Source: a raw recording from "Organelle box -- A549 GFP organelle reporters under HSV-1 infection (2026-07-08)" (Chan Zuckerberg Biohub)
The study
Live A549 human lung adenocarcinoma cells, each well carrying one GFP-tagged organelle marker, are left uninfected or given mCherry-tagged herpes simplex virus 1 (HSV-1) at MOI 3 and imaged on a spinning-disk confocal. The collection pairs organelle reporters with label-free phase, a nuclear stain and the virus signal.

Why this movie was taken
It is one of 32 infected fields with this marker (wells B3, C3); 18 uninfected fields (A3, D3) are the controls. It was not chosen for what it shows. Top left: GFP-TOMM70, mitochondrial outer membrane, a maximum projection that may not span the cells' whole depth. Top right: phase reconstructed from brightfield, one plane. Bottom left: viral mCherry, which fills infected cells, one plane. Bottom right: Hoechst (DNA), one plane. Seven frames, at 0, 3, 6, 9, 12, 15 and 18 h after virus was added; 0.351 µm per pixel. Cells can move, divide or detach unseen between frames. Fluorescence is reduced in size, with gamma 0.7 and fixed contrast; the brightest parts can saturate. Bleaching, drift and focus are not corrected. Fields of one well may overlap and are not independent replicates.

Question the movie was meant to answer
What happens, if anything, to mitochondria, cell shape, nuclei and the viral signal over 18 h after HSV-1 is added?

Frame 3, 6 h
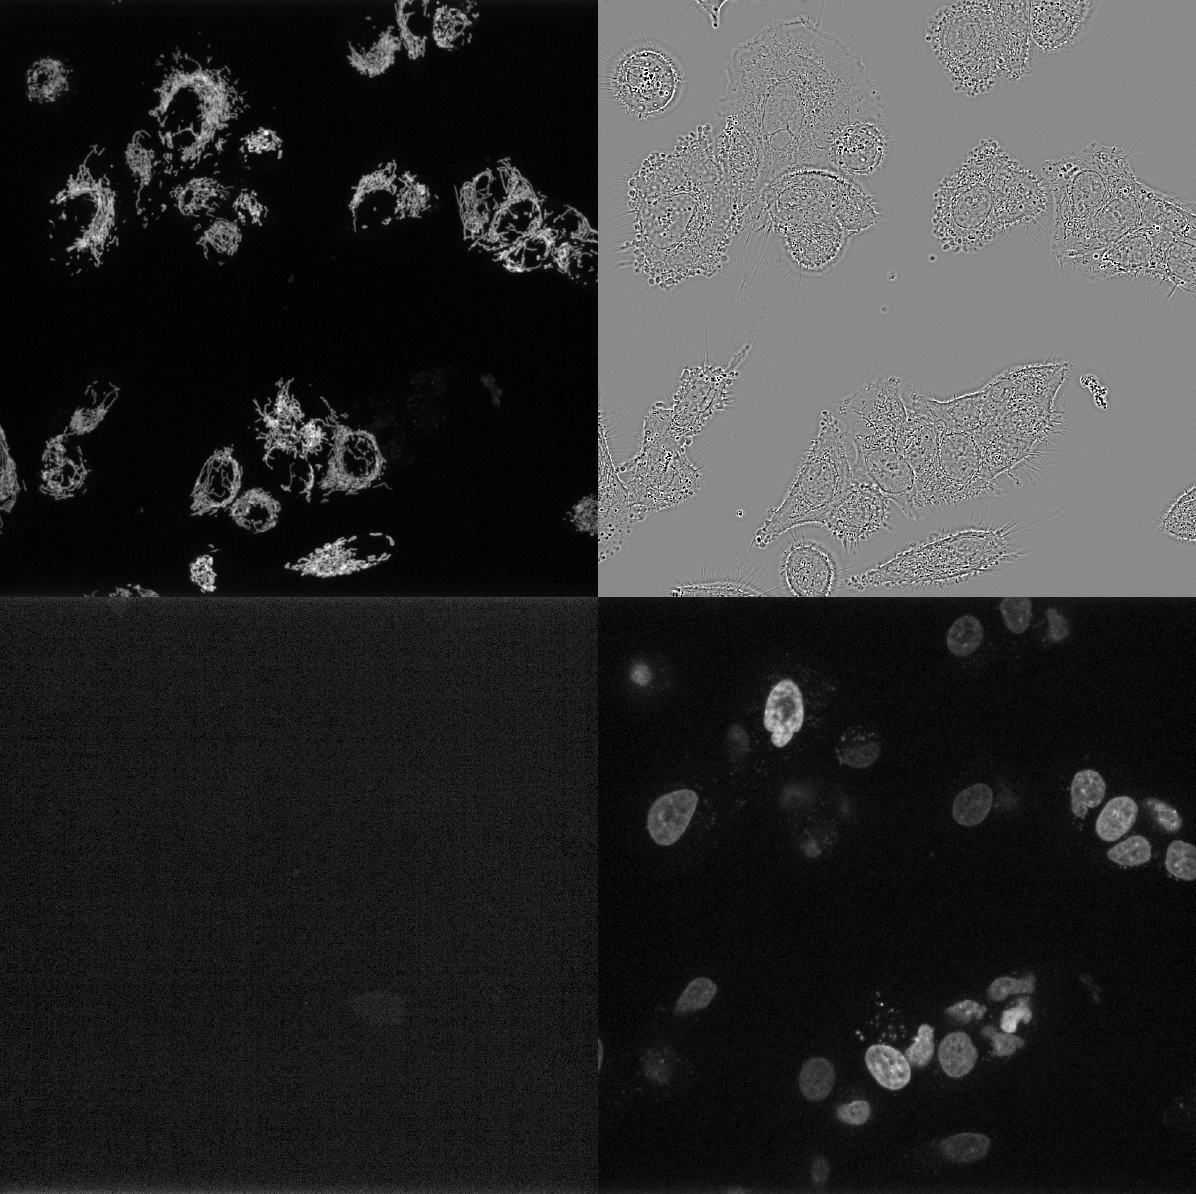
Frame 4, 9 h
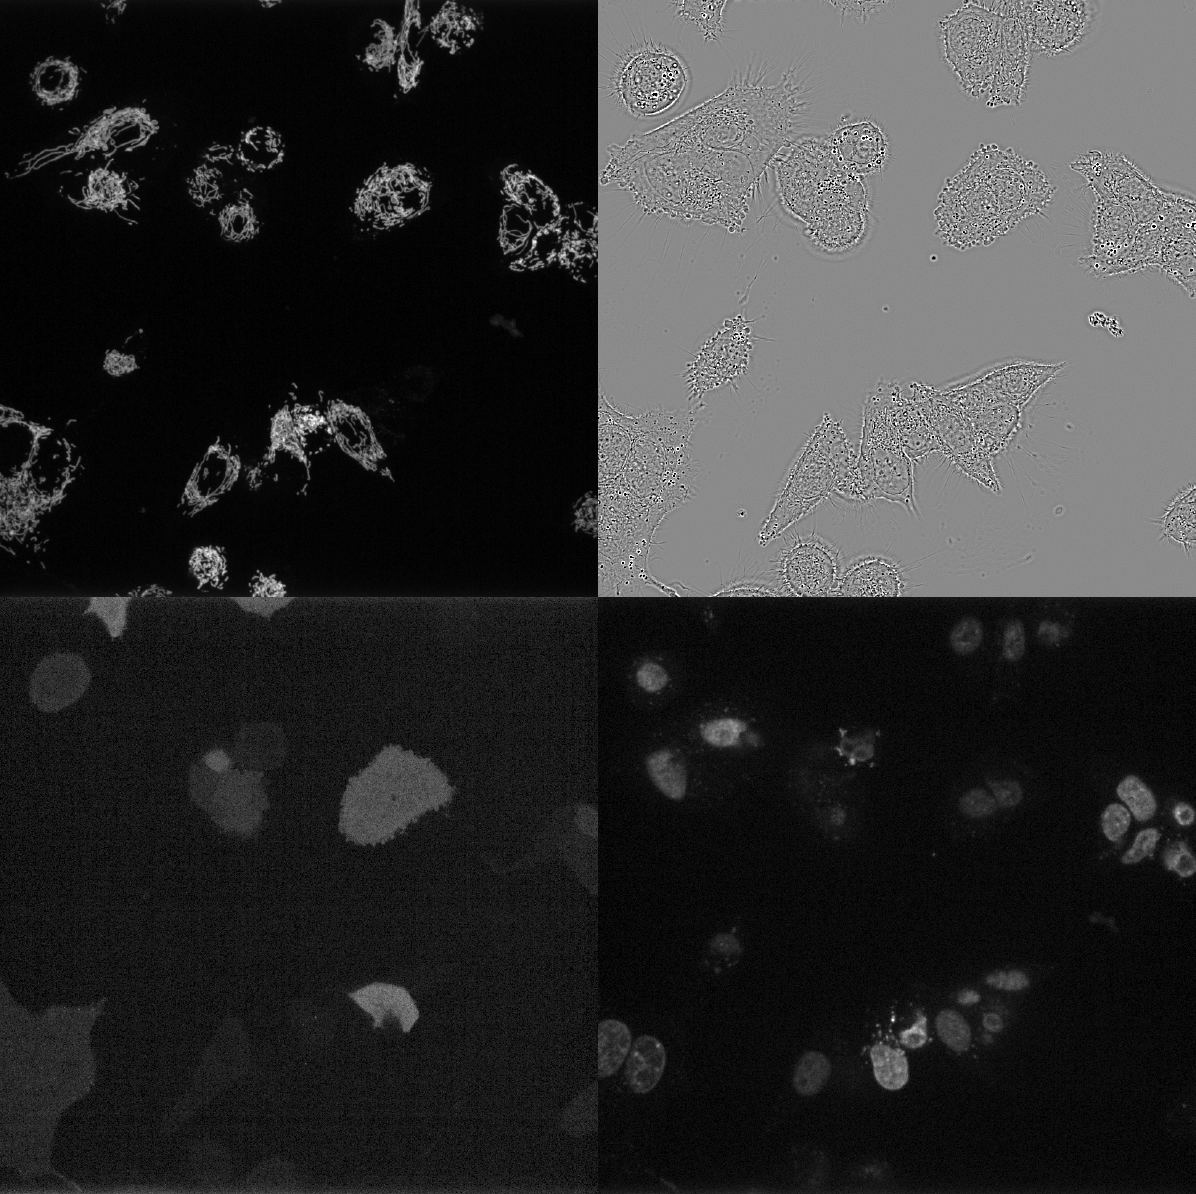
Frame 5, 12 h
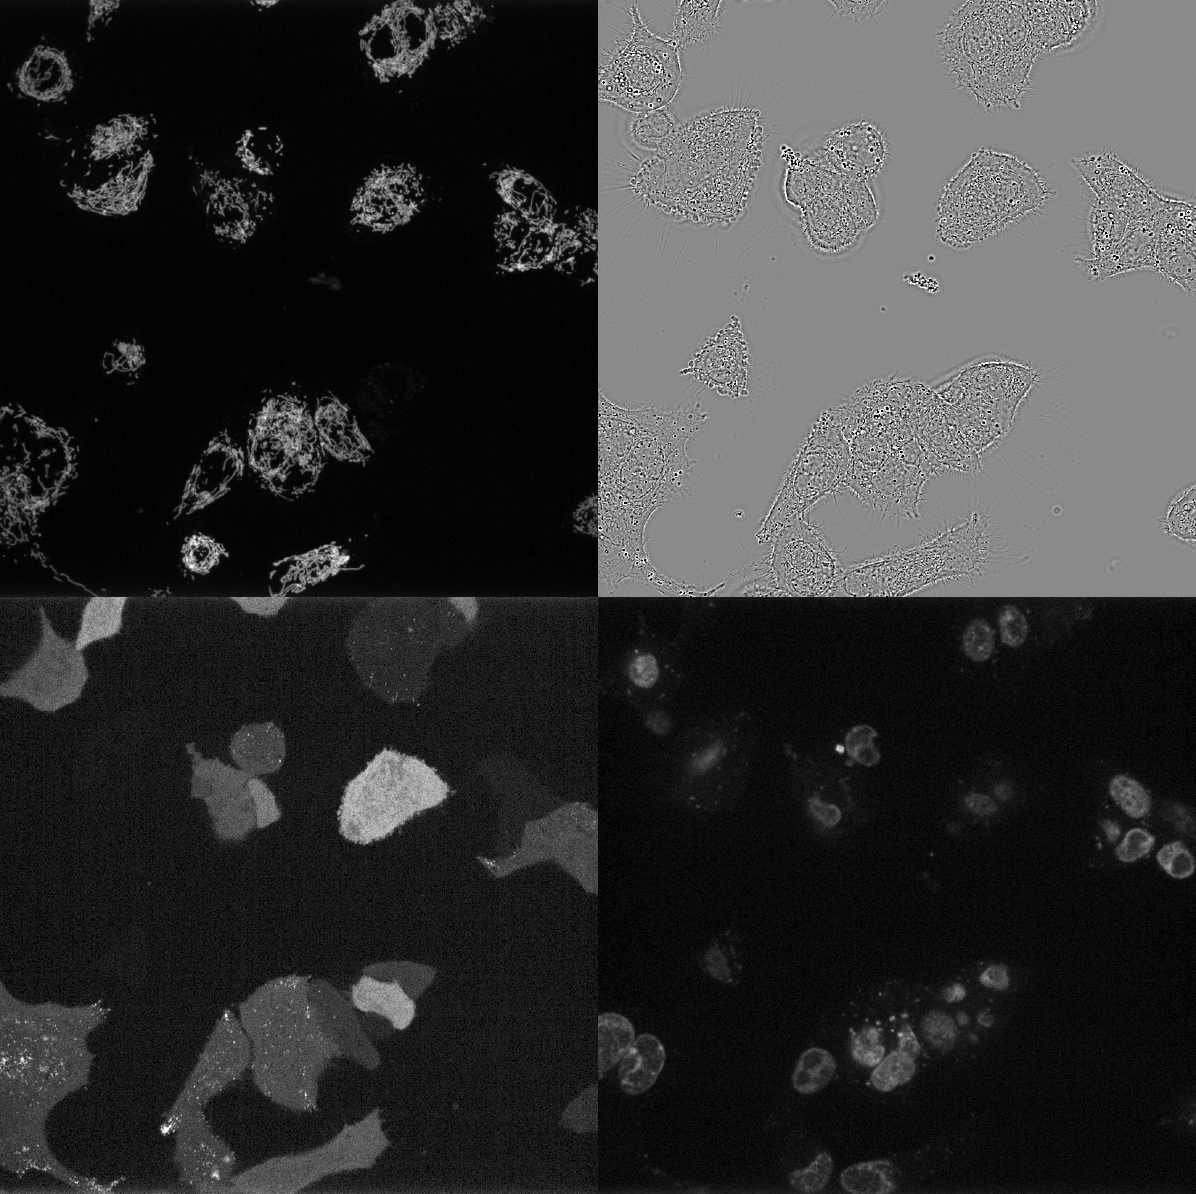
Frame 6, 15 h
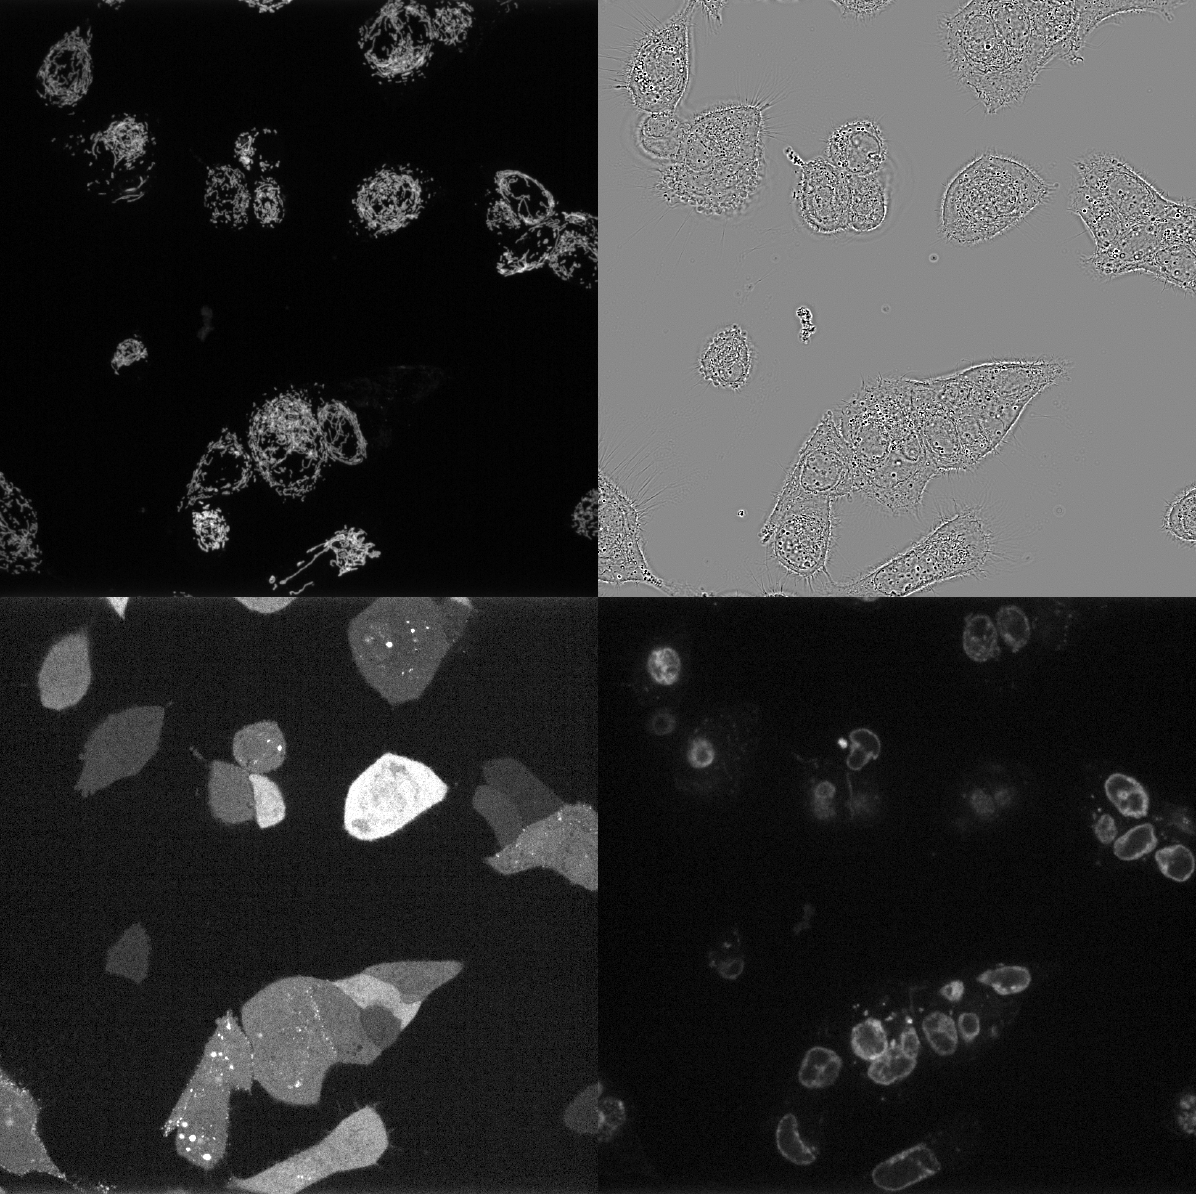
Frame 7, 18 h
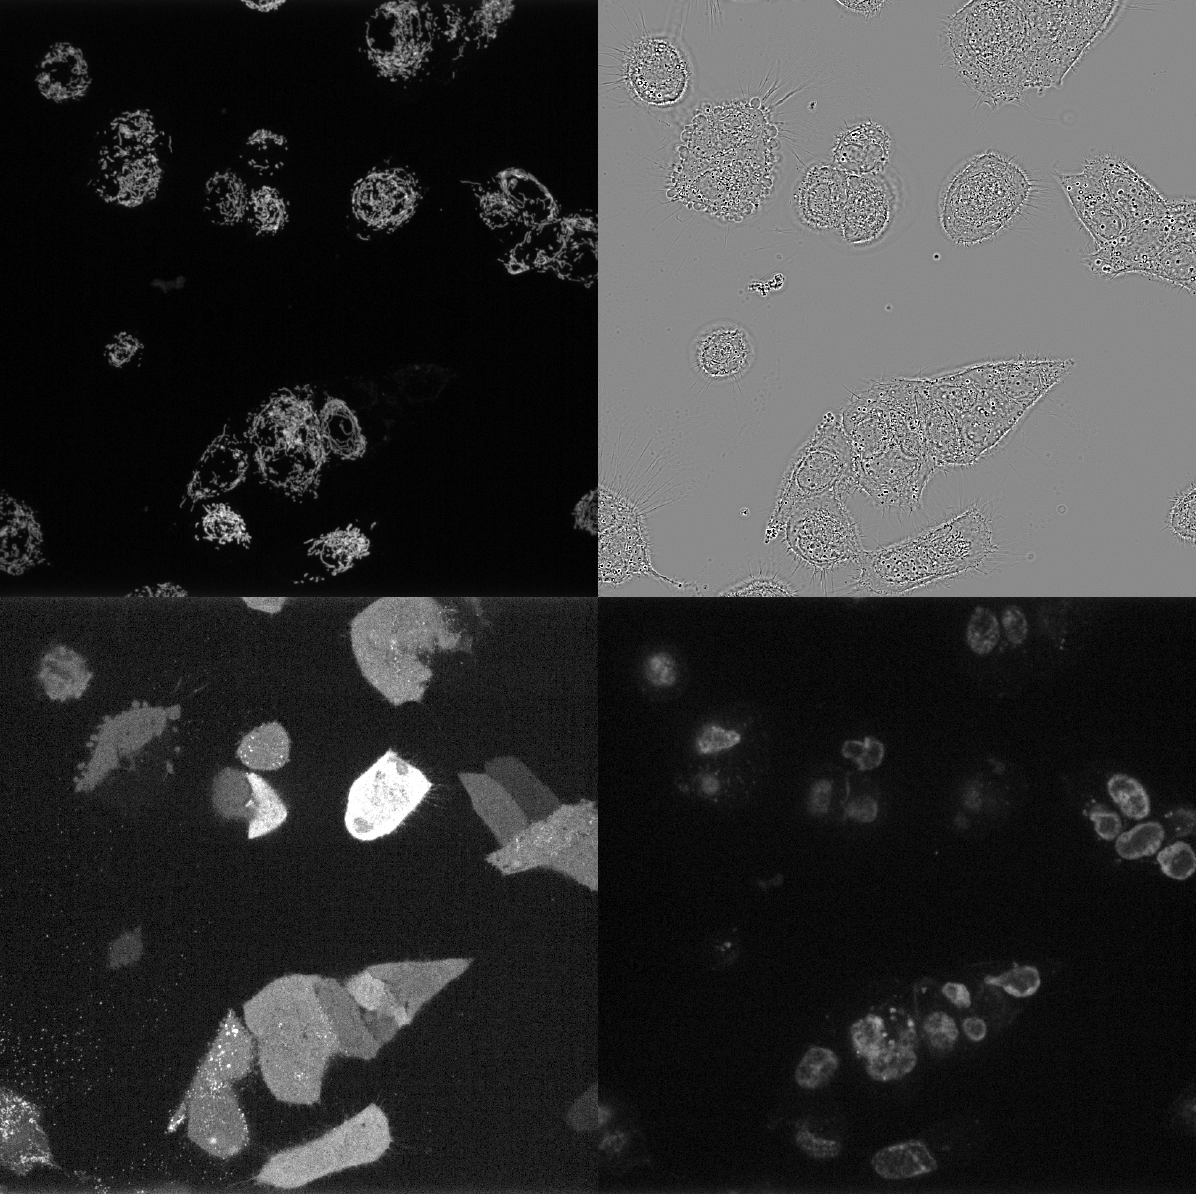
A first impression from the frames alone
MCherry specks lie where cells had previously been attached. Seen: more than a hundred specks dot the substrate at 18 h, nearly all on formerly covered ground, and are almost absent from two other infected fields. Inference: retracting cells may leave membrane tracks or migrasome-like remnants containing mCherry, or release virus or vesicles that settle there. A plane nearer the substrate may explain why they become visible only now, but not why they match former footprints.

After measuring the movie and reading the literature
Red specks on ground infected cells vacated
In one of four herpes-infected fields, at the last time point only, about 130 tiny red specks were seen on the glass, nearly all where cells had earlier been attached; what they are and when they arrived could not be tested.

The claim does not generalise: three other infected fields show 1, 2 and 0 specks on 5,569-9,484 um2 of vacated ground. Speck identity, source and arrival time cannot be tested with these channels, and uninfected fields have too little vacated ground to serve as a control.

What is seen. In this field A549 cells contract and leave fans of retraction fibres and ringed dots on the glass, visible in phase at 15 and 18 h. At 18 h the viral mCherry slice shows round specks about 0.7 um wide: 162 detections, against 0-6 in earlier frames and 3 of opposite sign. With drift-corrected footprints, 127 of 130 lie on formerly covered ground. The left third holds 119 of the 130 and was mostly covered anyway; elsewhere the count is 11 of 11. Rigid shifts of the whole pattern match as well in only 0.03-0.04% of cases, and the contrast holds at matched distance from cells. Of eight mixed blocks containing specks, seven agree and one does not. The specks have no GFP or Hoechst partner at 18 h.

What is inferred. Membrane residue, migrasome-like swellings, or released virus and vesicles stuck to residue all fit. Specks favour textured phase ground locally, but at most a fifth coincide with individual phase dots, only at a 3-4 px offset that conflicts with the cell-outline registration. Density is highest on ground left after 12 h, as expected for shedding by mCherry-filled cells. Yet 49 of 130 lie on ground last covered at 0-6 h, 20 of them over 6 um from later footprints. Later capture is possible, but linked fibres and unseen visits between frames are too.

Onset is uncertain. mCherry is a single slice. Sharper phase fibres at 18 h and a marginal trace at the same places at 15 h suggest a plane nearer the glass, but other measures did not confirm it. Projection, gamma and size reduction would not create a footprint pattern; slice position could create the apparent onset.

No paper accompanies the record, which does not mention this. HSV-1 particles accumulating at adherent edges (PMC10883806) and HSV-2 virions in migrasomes (PMC12510583) are published. What remains is one unreplicated example. A z-stack from the glass with capsid, membrane and TSPAN4 labels, and uninfected cells made to retract, would decide.

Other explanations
(a) A focal plane nearer the glass at 18 h explains the sudden onset (~55% as a contributor; does not explain the footprint match). For: phase fibres sharper at 18 h; trace signal at 15 h at the same positions (0.46 against 18.5 grey, z 2.6; t 2.1). Against: other blur widths were not significant (t 1.6 and 1.4); mCherry collar and edge-tail measures hardly changed from 15 to 18 h; phase and mCherry planes need not be the same.
(b) Released virions or vesicles captured by residue, rather than torn from cells (~35%; overlaps the best explanation). For: ground vacated by 6 h and >6 um from any later footprint still holds 20 specks, 6.7 per 1000 um2; >10 um, 7 specks. Against: attached fibres may be longer than that, and visits between 3 h frames are unseen.
(c) Autofluorescent residue with no viral content (~12%): no adequate uninfected control.
(d) Uniformly settling debris or inoculum (~5%): never-covered ground has 3 of 130.
(e) Detector noise (<2%); GFP or Hoechst bleed-through (<3%).
(f) Projection, averaging or display: mCherry is a single slice, not a projection. Size reduction, fixed contrast and gamma can change apparent size and detectability but not place spots on footprints. Slice choice can create the apparent onset.

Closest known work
PMC10883806 (opened), nearest: single HSV-1 particles exit and accumulate at cell peripheries, protrusions and adherent edges in several cell types. Same: HSV-1 and small fluorescent spots at the adherent periphery. Differs: tagged virions, about 6-7 h, on cells rather than vacated ground.
PMC12510583 (passages opened): review of virus-induced migrasomes, with HSV-2 virions in migrasomes from HaCaT cells. Same: retraction-fibre vesicles from infected cells. Differs: HSV-2, with purification evidence; the passages read do not mention HSV-1 in A549.
PMC5923088 (abstract only): HSV-1 microvesicle shedding, no footprint. PMC7617726, PMC11473597 (abstracts only): general migrasome biology.
Left as new: only the coincidence of mCherry specks with earlier cell footprints, in one HSV-1-infected A549 field.

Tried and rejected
Noise rejected. First footprint mask was too wide and hid the densest patch (66 specks; 60 of 66 on former ground); tightened in a check. First cross-time test lacked drift correction: it gave no mCherry signal at 15 h (z -0.3), raised GFP at specks at 0 h (z 9.3, n 13) and 3 h (z 5.4, n 14), low GFP at 6 h (z -3.1) and low Hoechst at 3 h (z -4.7). The drift-corrected repeat shows no raised GFP; Hoechst was not repeated across time. Corrected phase energy is raised at specks at 0, 3, 15 and 18 h (z 2.8, 4.9, 7.8, 15.3) but not at 6 h (z -0.5); controls there were not local, so the local ring test is preferred. No mCherry trace at 12 h. Proximity to cells alone rejected. One-to-one overlay with phase dots not shown. Focus test inconclusive. One script stopped on an edge error and was rerun. Of the 7 specks at 15 h, only 1 is near the lower-left patch.

